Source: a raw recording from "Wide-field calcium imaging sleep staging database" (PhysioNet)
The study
A collection of GCaMP recordings of 12 mice at 16.81 Hz, divided into 10 s epochs that the authors scored as wake, NREM sleep, REM sleep or artefact. As its title says, the database is for sleep staging from wide-field calcium imaging.

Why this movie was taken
It is one recording of many, not picked for what it shows; this minute was chosen to hold a change of state if there was one. It shows live wide-field GCaMP (calcium) signal over the whole dorsal cortex, as processed by the authors, front apparently up; single cells are not resolved. Scored states: awake 0-30 s, NREM 30-40 s, awake 40-50 s, NREM 50-60 s. Mid-grey is baseline, white +1.8%, black -1.8%, with one contrast throughout; outside the brain is black. The whole-brain mean appears to have been removed, so shared slow waves are hidden and regions can look opposed. There are 504 frames over 0-60 s (about 0.12 s apart), each the mean of 2, enlarged 4-fold. Scale, GCaMP variant and scoring method are not stated; no stimulus is mentioned.

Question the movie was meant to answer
How is the calcium signal distributed over the dorsal cortex from moment to moment, and does its pattern differ between epochs scored awake and NREM sleep?

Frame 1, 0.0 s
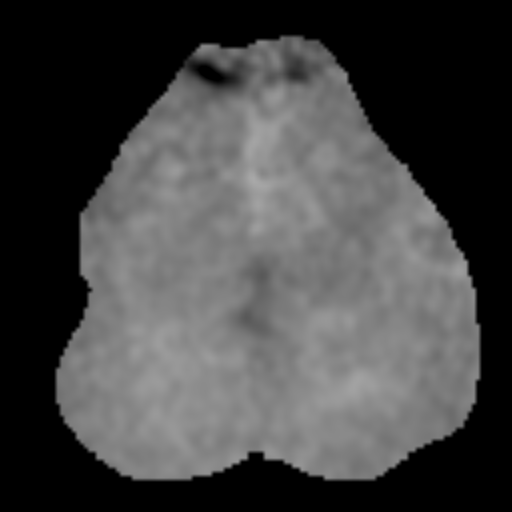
The mouse's dorsal cortex fills the field as two hemispheres: frontal and motor areas toward the nose, somatosensory areas laterally, retrosplenial cortex along the posterior midline and visual areas at the back. When neurons fire, calcium enters and GCaMP fluoresces more, so each point reports the pooled activity of many cell bodies, dendrites and axons. Callosal axons and shared thalamic and neuromodulatory input normally couple matching areas across the midline. In other work, arousal-related acetylcholine and noradrenaline keep awake cortex relatively desynchronised, whereas in NREM sleep neurons alternate together between firing and silence, producing large slow waves. This recording asks whether regional patterns change as the animal passes between the two states.

The cortex is now in an epoch scored awake, and no large region is strongly engaged relative to the rest. Calcium sits near baseline across most of both hemispheres, slightly higher along the frontal midline and in patches of posterior cortex, and lower near the midline in probable retrosplenial cortex. With the whole-brain mean apparently removed, this flatness cannot exclude a shared rise or fall. The sharply confined deficit at the anterior edge, stronger on one side, is probably blood-vessel absorption or movement rather than silenced neurons; one frame cannot settle that.

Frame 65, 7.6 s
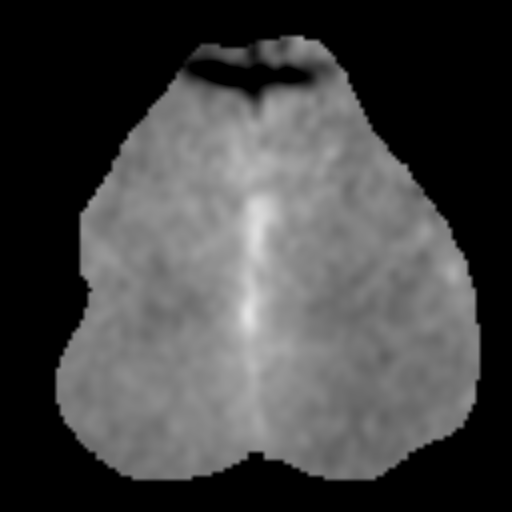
The awake cortex keeps shifting its regional balance over seconds instead of settling into one pattern. At 1.3 s, calcium is relatively low in posterior-lateral, probably visual, cortex, more clearly in one hemisphere. Paired bands of probable somatosensory cortex dip weakly at 2.3 and 3.7 s and more deeply at 5.5 s, by about 0.6%, while visual cortex is relatively high; the contrast reverses by 7.0 s. The rough mirror symmetry fits callosal and shared thalamic coupling, and the repeats suggest shared drive that waxes and wanes every two seconds or so, although with the mean removed a dip may only mean less activity than elsewhere.

The midline then changes most: the previously low retrosplenial strip rises by 7.6 s, joining a raised strip in front of it. Medial neurons may contribute, but a signal this narrow, crossing several areas, probably also reflects blood-volume change or movement at the superior sagittal sinus. The anterior deficit flips to an excess and back three times before 4.5 s, each within about a second, then returns and spreads across both sides. Such switching strengthens the vascular or movement reading over neuronal silencing.

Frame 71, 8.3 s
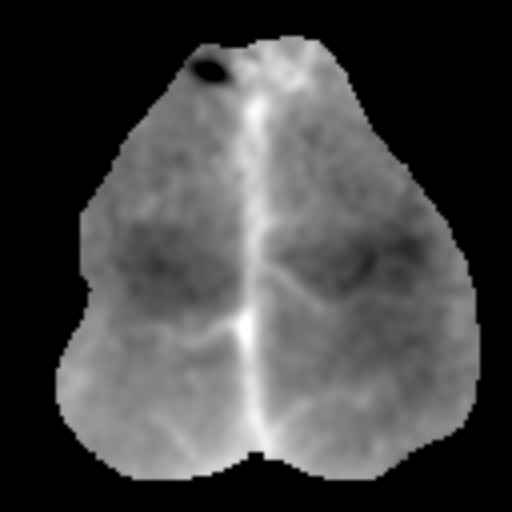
A relative loss of activity moves forward into probable somatosensory cortex on both sides. In one hemisphere visual and lateral posterior cortex dips first, to about -0.5% by 7.9 s. Paired somatosensory dips emerge at 7.9-8.0 s and deepen to about -0.7% by 8.3 s, while that visual area is already recovering and lateral posterior cortex stays low. The near-simultaneous paired fall suggests a shared reduction in firing, probably coordinated through callosal or thalamic input; the earlier one-sided dip suggests a local start. GCaMP decay would smooth the onset, and a smaller rise elsewhere could contribute.

The midline signal now spans nearly the whole length of the brain and sprouts thin side branches, which look like veins draining into the superior sagittal sinus. This makes the earlier retrosplenial reading less likely. Vessels contain no GCaMP neurons, so if the surrounding cortex dimmed together, removing the mean could make them look raised; blood-volume change or movement could do the same. The anterior deficit shrinks to one side, again unlike a stable silent area. A brief dip like this does not by itself contradict the awake score.

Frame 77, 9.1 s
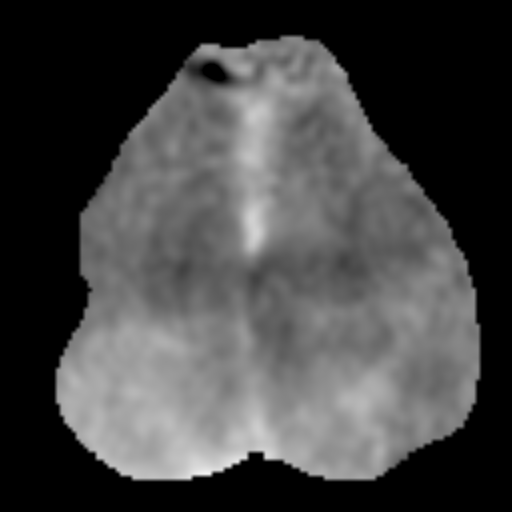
Somatosensory cortex is coming back toward the cortical average while posterior, probably visual, cortex becomes relatively more active. The paired dips stay deep until about 8.7 s, then grow shallower over the next 0.4 s. What remains lies closer to the midline, reaching medial parietal and probable retrosplenial cortex, especially in one hemisphere. The dip thus lasts roughly a second, probably a brief shared loss of drive. Posterior calcium is raised on both sides but unequally: broadly in one hemisphere, as a lateral patch in the other. That patch outlasts the fading vein beside it, so neurons probably contribute.

The venous branches fade almost together by 8.8–9.1 s. That fits a recovering whole-cortex signal no longer making vessels look raised, though blood volume or movement could also reverse. The midline loses signal mainly behind its middle, while the broader frontal strip persists; a shared offset alone would not predict this split, so medial frontal neurons may contribute there.

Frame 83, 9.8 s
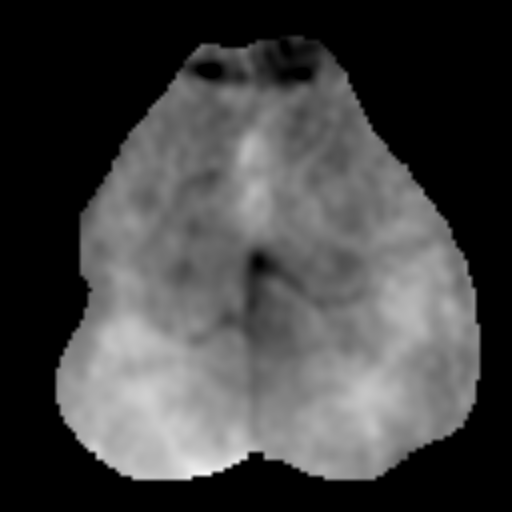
Posterior and lateral cortex become relatively more active as the somatosensory dips shrink further. Raised calcium strengthens across probable visual cortex on both sides, and from about 9.4 s it extends forward along the lateral cortex of the hemisphere that had only a patch, probably into lateral somatosensory or auditory areas. This makes the two sides more alike, as shared thalamic or callosal drive would.

The veins reverse: the posterior midline falls below baseline from 9.3 s, and thin low branches emerge from it by 9.5 s. If most of the cortex is now rising together, removing the mean would push neuron-free vessels down, the mirror image of 8.3 s; blood-volume change or movement could do the same. The deficit beside the midline is wider than a vein in one hemisphere, so retrosplenial neurons may also lag. The frontal strip shortens and weakens but stays raised, so a shared offset alone cannot explain it. The anterior deficit is again on both sides.

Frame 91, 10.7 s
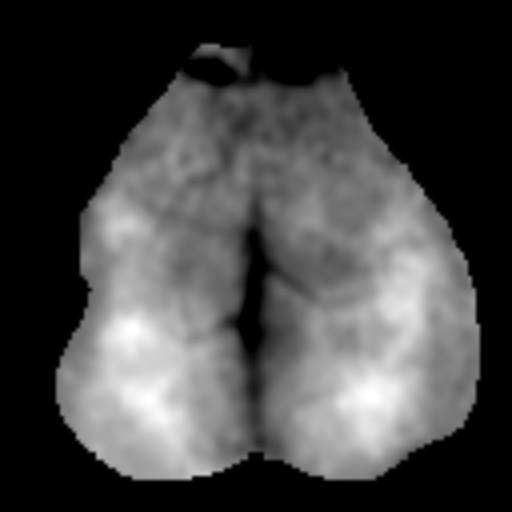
Visual and lateral, probably somatosensory, cortex on both sides reaches its highest relative calcium after a gradual build-up. The paired patches have been strengthening for about two seconds, visual areas from near average at 8 s to about +1% by 10.4 s, which fits shared thalamic or arousal-related drive. At 10.6 s they brighten once more, reaching about +1.4%, but that last step comes within 0.12 s and is not confined to them: most cortex away from the midline rises together by about 0.2%.

The midline falls far below baseline in the same step, the low sinus visibly widens and the anterior deficit enlarges. With the whole-brain mean removed, a deficit that large must lift everything else, so the step is probably mostly an offset rather than firing. The side veins support this, because their contrast with neighbouring cortex does not deepen as it would in a real cortical rise. Slight brain movement or a rapid change in sinus blood is therefore likelier than sudden neuronal silence, perhaps as the animal moved, although no behaviour is recorded. The frontal strip is lost at the same moment, weakening my earlier suggestion of medial frontal neurons. The scored state remains awake, so this is not a scored sleep transition.

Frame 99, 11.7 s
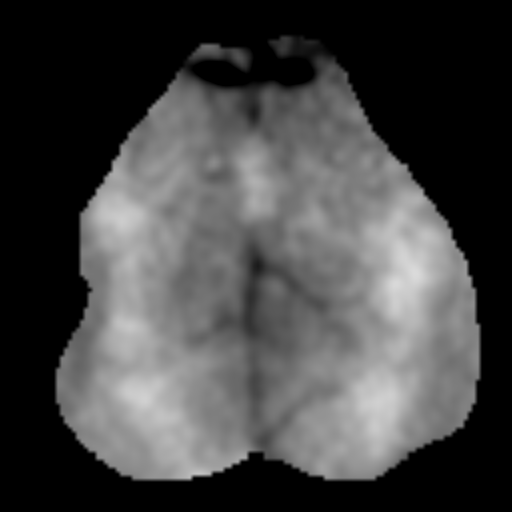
Visual cortex on both sides is losing its relative excess, while lateral, probably somatosensory, cortex is still at its peak. The posterior patches fall gradually from about +1.4% at 10.7 s to +0.8-0.9% at 11.7 s, most clearly in one hemisphere, whereas the paired lateral patches hold or rise slightly, to +0.6-0.8%. Lateral cortex also climbed later than visual cortex, so activity probably passes from one to the other rather than stopping everywhere at once. Waning visual drive plus calcium clearance and GCaMP decay would give the slow fade, and the mirror symmetry persists.

The midline deficit narrows over the same second and its front end retreats toward the back, while the frontal strip reappears from about 11.3 s and lengthens behind it. This coordinated swap along one line favours changing sinus blood or brain movement easing off over medial neurons switching on. The lateral patches hold as the midline deficit eases, so they are probably largely neuronal rather than by-products of it. Side veins remain low, again dissociated from the midline. The epoch is still scored awake.

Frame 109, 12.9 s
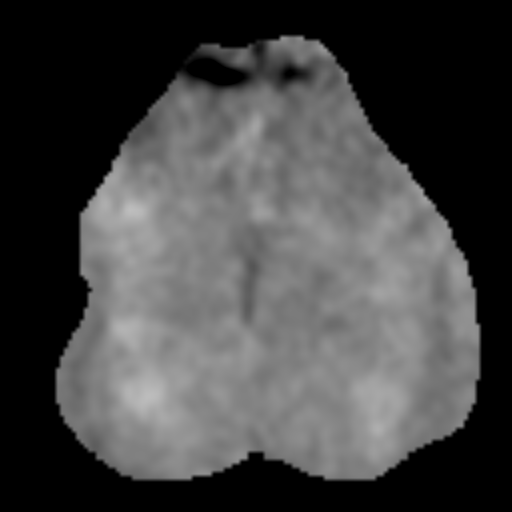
The lateral somatosensory and visual areas are finishing their shared bout of activity, and the cortex is returning to a nearly even balance. Their relative calcium falls on both sides through 12.5 s, while the low medial parietal and probable retrosplenial cortex climbs back to average. This gradual, paired convergence fits fading common drive, with calcium clearance and GCaMP decay smoothing the end. By 12.9 s small lateral and visual patches persist more clearly in one hemisphere, so local activity probably outlasts the shared input there.

The side veins fade as the lateral excess shrinks and are barely traceable by 12.5 s. This revives the idea that they looked low because surrounding cortex was high, although blood volume could also be recovering. The anterior deficit nearly disappears at 12.3–12.5 s and returns by 12.6 s, too fast for slow blood-volume change; brain movement or breathing and heartbeat pulsation is likelier. With the mean removed, this evenness cannot show that the still-awake cortex is quiet.

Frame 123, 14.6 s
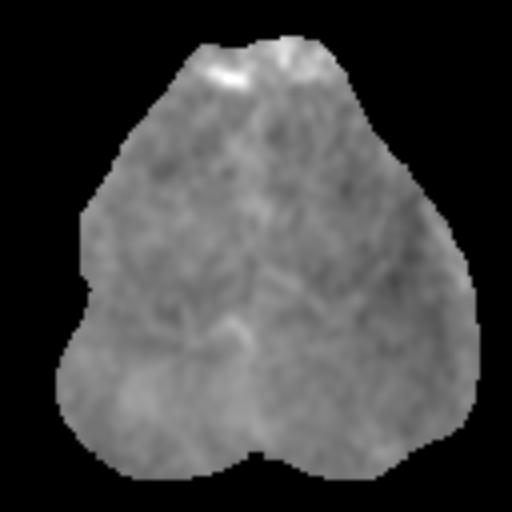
The awake cortex lets its last visual and lateral activity run down, then loses its left-right balance. The visual patch that outlasted its partner holds until about 13.5 s and fades gradually, as waning local drive and GCaMP decay would produce. Medial parietal areas dip weakly on both sides around 13.7 s. By 14.6 s lateral, probably somatosensory, cortex is low in one hemisphere only, unlike the paired dips at 8.3 s. Firing may have dropped there, but a raised rim appears beside it from 14.0 s as the anterior deficit turns into an excess, so a small brain shift could contribute.

Thin venous branches become raised on both sides by 14.6 s, while the midline deficit disappears. As at 8.3 s, a shared cortical fall hidden by mean removal could lift neuron-free vessels, though falling blood volume would also let more fluorescence through. The epoch is still scored awake, so this is not a scored sleep transition.

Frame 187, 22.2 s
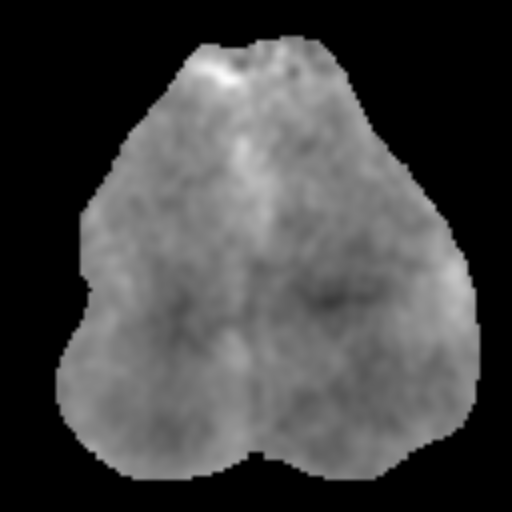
The awake cortex shifts its balance forward and outward, away from medial parietal and then visual areas. At 15.4-15.9 s visual cortex is slightly raised while frontal and lateral areas sit low on both sides, so the lateral deficit of 14.6 s has become paired. Parietal cortex then stays below average from about 17 s, by 0.2-0.5%, which fits a lasting loss of drive; the neighbouring medial somatosensory dip instead comes and goes, nearly gone at 18.9 s and back by 20.7 s. Frontal and lateral cortex is relatively high by 18.4-19.7 s. Visual cortex loses its excess over the same interval and falls to about -0.3% in one hemisphere and -0.6% in the other at 19.8 s, partly recovers by 21.2 s, and is dipping again at 22.2 s.

The anterior edge turns from excess to deficit at 17.5 s, flickers back briefly at 19.2 s and returns to excess at 20.6 s, still suggesting movement or a vessel. The frontal midline strip strengthens during that deficit but outlasts it, so sinus blood or medial frontal neurons may contribute. Drowsiness is possible, but the epoch is scored awake and the pattern alone cannot show it.

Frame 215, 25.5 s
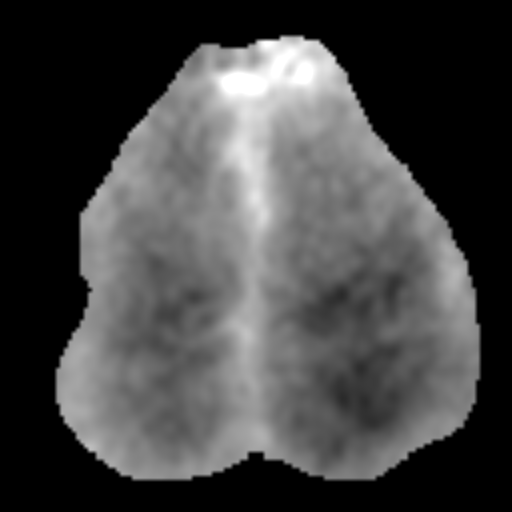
Parietal and medial somatosensory cortex is losing activity relative to the rest, and posterior, probably visual, cortex is joining it, more strongly in one hemisphere. There the deficit spreads backward by 23.3 s and forms a distinct visual focus by 24.5 s that keeps deepening. The opposite hemisphere follows more weakly, darkening clearly only at 24.9–25.5 s. The parietal dips persist in every sample, so over this interval a sustained loss of drive fits better than separate one-second dips. Shared thalamic or arousal input probably weakens on both sides, with local differences setting its depth, although increasing blood absorption could also produce so slow a decline.

The midline excess extends behind the frontal strip at 24.9 s and spans the brain by 25.5 s, as the cortical dips deepen. As at 8.3 s, a hidden shared cortical fall could make the sinus look raised, but its strongest part adjoins the growing anterior excess, so movement or blood change probably contributes. The epoch is still scored awake; waning arousal is possible but not shown.

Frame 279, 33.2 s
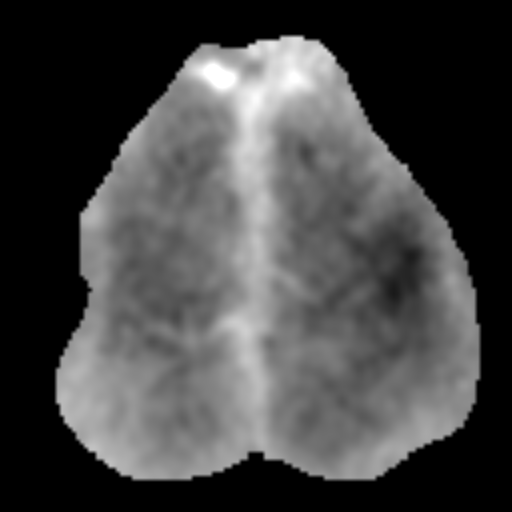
The cortex enters the epoch scored NREM at 30 s with its posterior deficit already in place and no obvious switch in pattern. The dips of 25.5 s shallow without clearing: visual cortex in the less affected hemisphere first deepens to about -0.7% near 28 s, and both sides still sit at -0.4 to -0.5% at 29.3 s. They deepen again to about -0.6% and -0.9% at 30.8 s, while frontal and lateral cortex rises briefly, then shallow slowly over two seconds. Shared drive was probably waning before sleep was scored, but blood volume rises strongly in NREM in other work [PMC7758068] and could also lower the signal.

Between 32.3 and 33.2 s the deficit moves to lateral, probably somatosensory, cortex, deeper in one hemisphere (-0.7%) than the other (-0.4%), while visual cortex returns toward average. A local silent period of NREM could do this, though a change lasting a second is slow for one, and its shared part would be removed. Unequal lateral lowering, with raised veins and an anterior excess, occurred at 14.6 s in wake, so this combination is not specific to sleep. The frontal midline strip persists through every anterior reversal, so it is at least partly independent of them.

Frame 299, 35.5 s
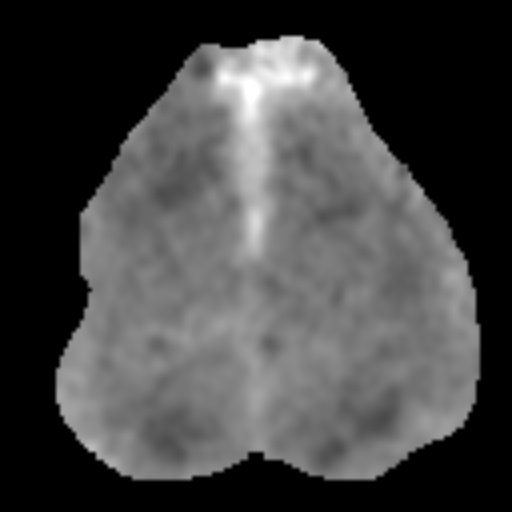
Lateral somatosensory cortex regains its activity over about two seconds, while a weaker deficit lingers in frontal cortex and then eases. The deep lateral dip lessens from 34.0 s, just as its weaker partner in the opposite hemisphere peaks around 34.0-34.4 s, both near -0.5%. This paired but unequally timed loss fits shared thalamic or callosal withdrawal. Frontal and anterolateral, probably motor, cortex is low on both sides at 34.0-35.0 s, by about 0.4%, and in one hemisphere is still low at 35.5 s, so the deficit outlasts the lateral one farther forward. In other work, single NREM silent periods usually last a fraction of a second, so this is probably several blurred by GCaMP decay, or a slower fluctuation. As it ends, visual cortex loses its relative excess and small dips appear on both sides by 35.5 s.

The raised veins and posterior midline fade mostly by 34.0-34.4 s, while the lateral dips remain. A hidden whole-cortex fall may have recovered first, leaving a regional lag, although blood volume could also change. The anterior edge partly reverses abruptly by 34.7 s without a matching lateral jump, making movement a poor explanation for the lateral recovery.

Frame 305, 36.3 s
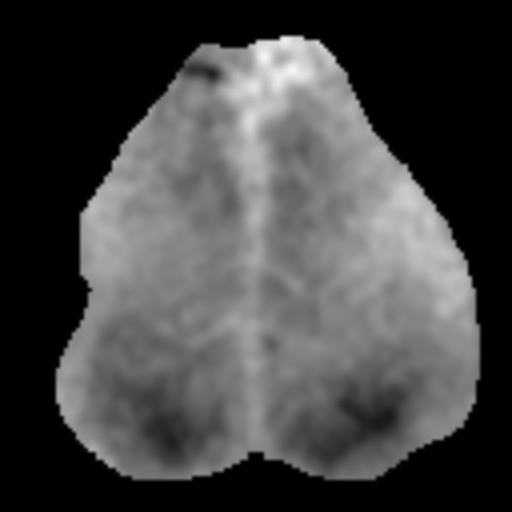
Visual cortex on both sides is losing activity relative to the rest, while lateral, probably somatosensory, cortex swings from its recent dip to an excess. The small visual dips of 35.5 s deepen and widen steadily to about -1% by 36.3 s, slightly more in one hemisphere. Such a graded, paired decline fits shared thalamic or callosal drive being withdrawn, with calcium clearance and GCaMP decay slowing it. The lateral rise becomes clear only at 36.0-36.1 s and is stronger on one side. Removing the mean would lift all areas evenly as visual cortex fell, so this local rise probably includes real firing.

The awake cortex at 22.2 s showed only a faint, mainly parietal relative of this contrast, about a quarter as strong. The strong form has so far appeared only in the NREM-scored epoch, but a single occurrence cannot make it a marker of sleep. The frontal midline strip weakens as the posterior midline and faint side veins brighten, perhaps through changing blood or a hidden shared fall. The one-sided anterior deficit returns at 36.0-36.1 s, but the visual decline began earlier, making movement a poor explanation for it.

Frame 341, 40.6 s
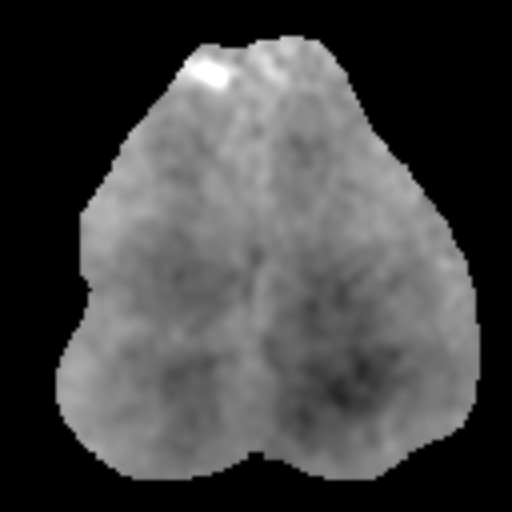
Visual cortex on both sides loses activity further, then recovers unequally, while the relative deficit spreads forward into parietal areas as the score returns to awake at 40 s. The visual dips are deepest around 37.0-37.7 s, at about -1.3% and -1.5%, just as lateral somatosensory cortex peaks near +0.9%; this is the widest gap between them so far. Visual cortex eases from 38.4 s, faster in one hemisphere. Lasting several seconds, its dips outlive a single NREM silent period, so slowly waning drive or several blurred together fits better. The lateral excess lingers farther back in one hemisphere until 39.8 s, then fades. Medial parietal dips emerge there by 39.8 s and appear on both sides by 40.6 s. Because this reorganisation starts before the boundary and resembles wake at 25 s, no sharp awakening signature is visible.

One winding vein brightens most, though its partner rises too, at 37.7 s, so a local blood change may add to mean removal. The frontal midline strip falls to baseline at 37.0 s as the anterior edge flips, then recovers by 38.3 s while the edge stays raised, so the two are partly independent.

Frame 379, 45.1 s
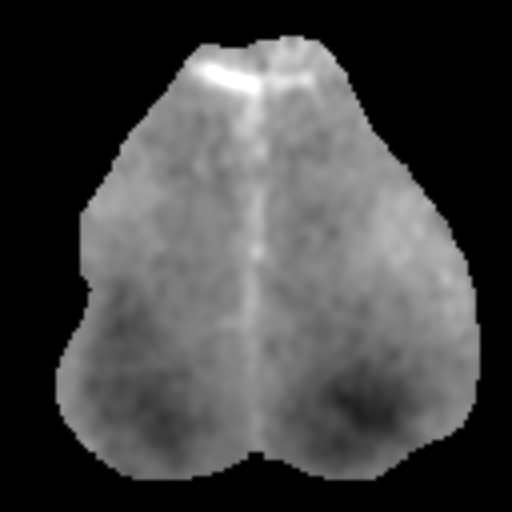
The awake-scored cortex moves its activity deficit from parietal areas back into visual cortex. Parietal and medial somatosensory dips persist through 42.1 s, then shrink. Visual cortex recovers almost fully in one hemisphere by 42.8-43.5 s, while the other keeps a low focus. Both visual areas are low by 44.4 s and reach about -0.8% and -1.1% by 45.1 s, when the recovered side's dip extends into lateral posterior cortex but stops short of somatosensory cortex. Shared thalamic or arousal drive probably weakens again on top of a lasting local difference. Lateral somatosensory cortex becomes relatively high, clearest in one hemisphere. The map closely repeats that of 37 s in NREM, with a visual-lateral gap a little over half as large, so the pattern itself does not separate the scored states, even if its strength differed here.

The midline excess grows backward and nearly spans the brain by 45.1 s. Its middle is strong at 43.5 s even as the anterior edge briefly flips on one side, so the two are partly independent. Sinus blood changes or a hidden shared cortical fall remain likelier than one medial neuronal population.

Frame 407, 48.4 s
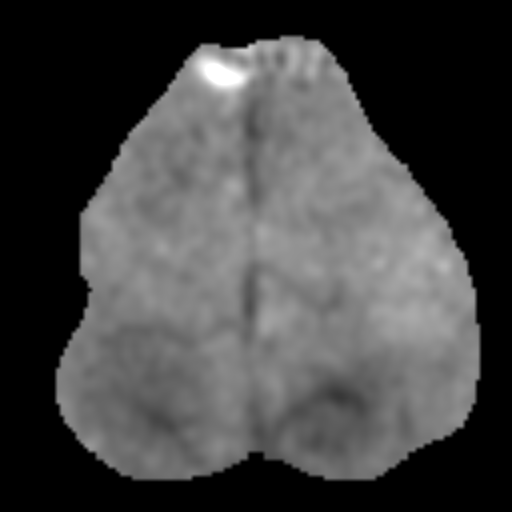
Visual cortex on both sides regains activity while the animal is still scored awake. Its paired dips hold through 46.8 s, then grow shallower over about 1.5 s, as returning shared thalamic or arousal drive would produce. By 48.4 s, narrow curved low lines stand out within the remaining deficits, so part of what is left is probably absorption by surface vessels rather than reduced firing. The lateral somatosensory excess, clear in one hemisphere only, fades to near average by 47.1 s and returns there by 48.1 s, while visual cortex is recovering. The two areas can therefore rise together and are not simply opposed by mean removal.

The veins reverse with this recovery. The midline is strongest at 45.7 s, breaks up by 47.4-47.8 s and is low along much of its length by 48.4 s; one curved side branch goes from raised at 46.8 s to low by 48.4 s. A hidden shared cortical fall giving way to a rise would do this, but so would blood volume increasing after low absorption. The anterior edge flips at 45.7 s and back without reversing the midline, so the movement or vessel effect there cannot explain this change.

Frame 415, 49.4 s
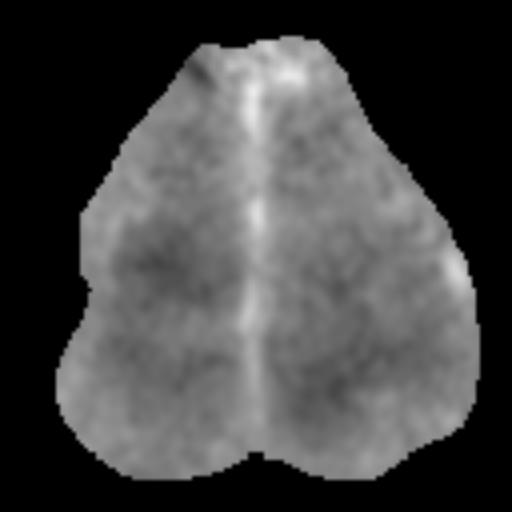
The relative loss of activity moves forward from visual into somatosensory and parietal cortex within about a second. Visual cortex deepens briefly at 48.6 s, more in one hemisphere, then climbs almost to average by 49.3 s. As it recovers, a somatosensory dip emerges at 48.8-49.0 s and deepens through 49.4 s, compact and strong in one hemisphere, at about -0.6%; in its partner the deficit is weaker and lies farther back, in parietal and lateral posterior cortex. Shared thalamic or arousal drive probably leaves neighbouring areas in turn, with local differences setting depth and place. The epoch is still scored awake; this precedes the NREM boundary by under a second but resembles the dip at 8 s, so it need not mark sleep onset.

The midline turns from low to raised, starting in its middle at 48.5 s and reaching both ends by 49.0 s, while most of the low side veins fade. A hidden shared cortical fall could contribute, but a uniform offset would not spread this way. The anterior edge flips only after the midline has begun, so sinus blood changes or uneven movement probably add to it.

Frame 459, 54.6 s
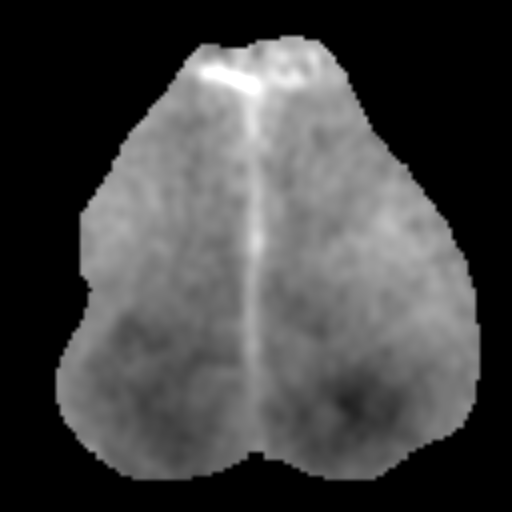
Visual cortex completes its recovery around the start of the NREM epoch at 50 s, then loses activity again on both sides. The somatosensory dip of 49.4 s is deepest near 49.5 s and outlasts the boundary, easing over about a second while visual areas are relatively high at 50.1-51.1 s. Those dips did not lead into a sustained sleep pattern. A lateral posterior focus then falls in one hemisphere from 51.1 s to about -0.7% at 52.3 s. Paired visual deficits are clear by 53.8 s and deepen to about -0.8% and -1.0% at 54.6 s, strongest in the opposite hemisphere, while lateral somatosensory cortex becomes relatively high on both sides. Shared thalamic or arousal drive probably wanes with unequal local effect. Nearly the same map, at similar strength, appeared at 45 s in wake, so it still does not identify NREM.

The posterior midline vanishes and side veins are low at 50.2 s; the full midline returns by 52.0 s, before the broad visual dip, through blood changes or a hidden shared fall. The anterior edge flips between 52.8 and 53.8 s, but visual cortex keeps darkening afterwards, so movement alone is a poor explanation.

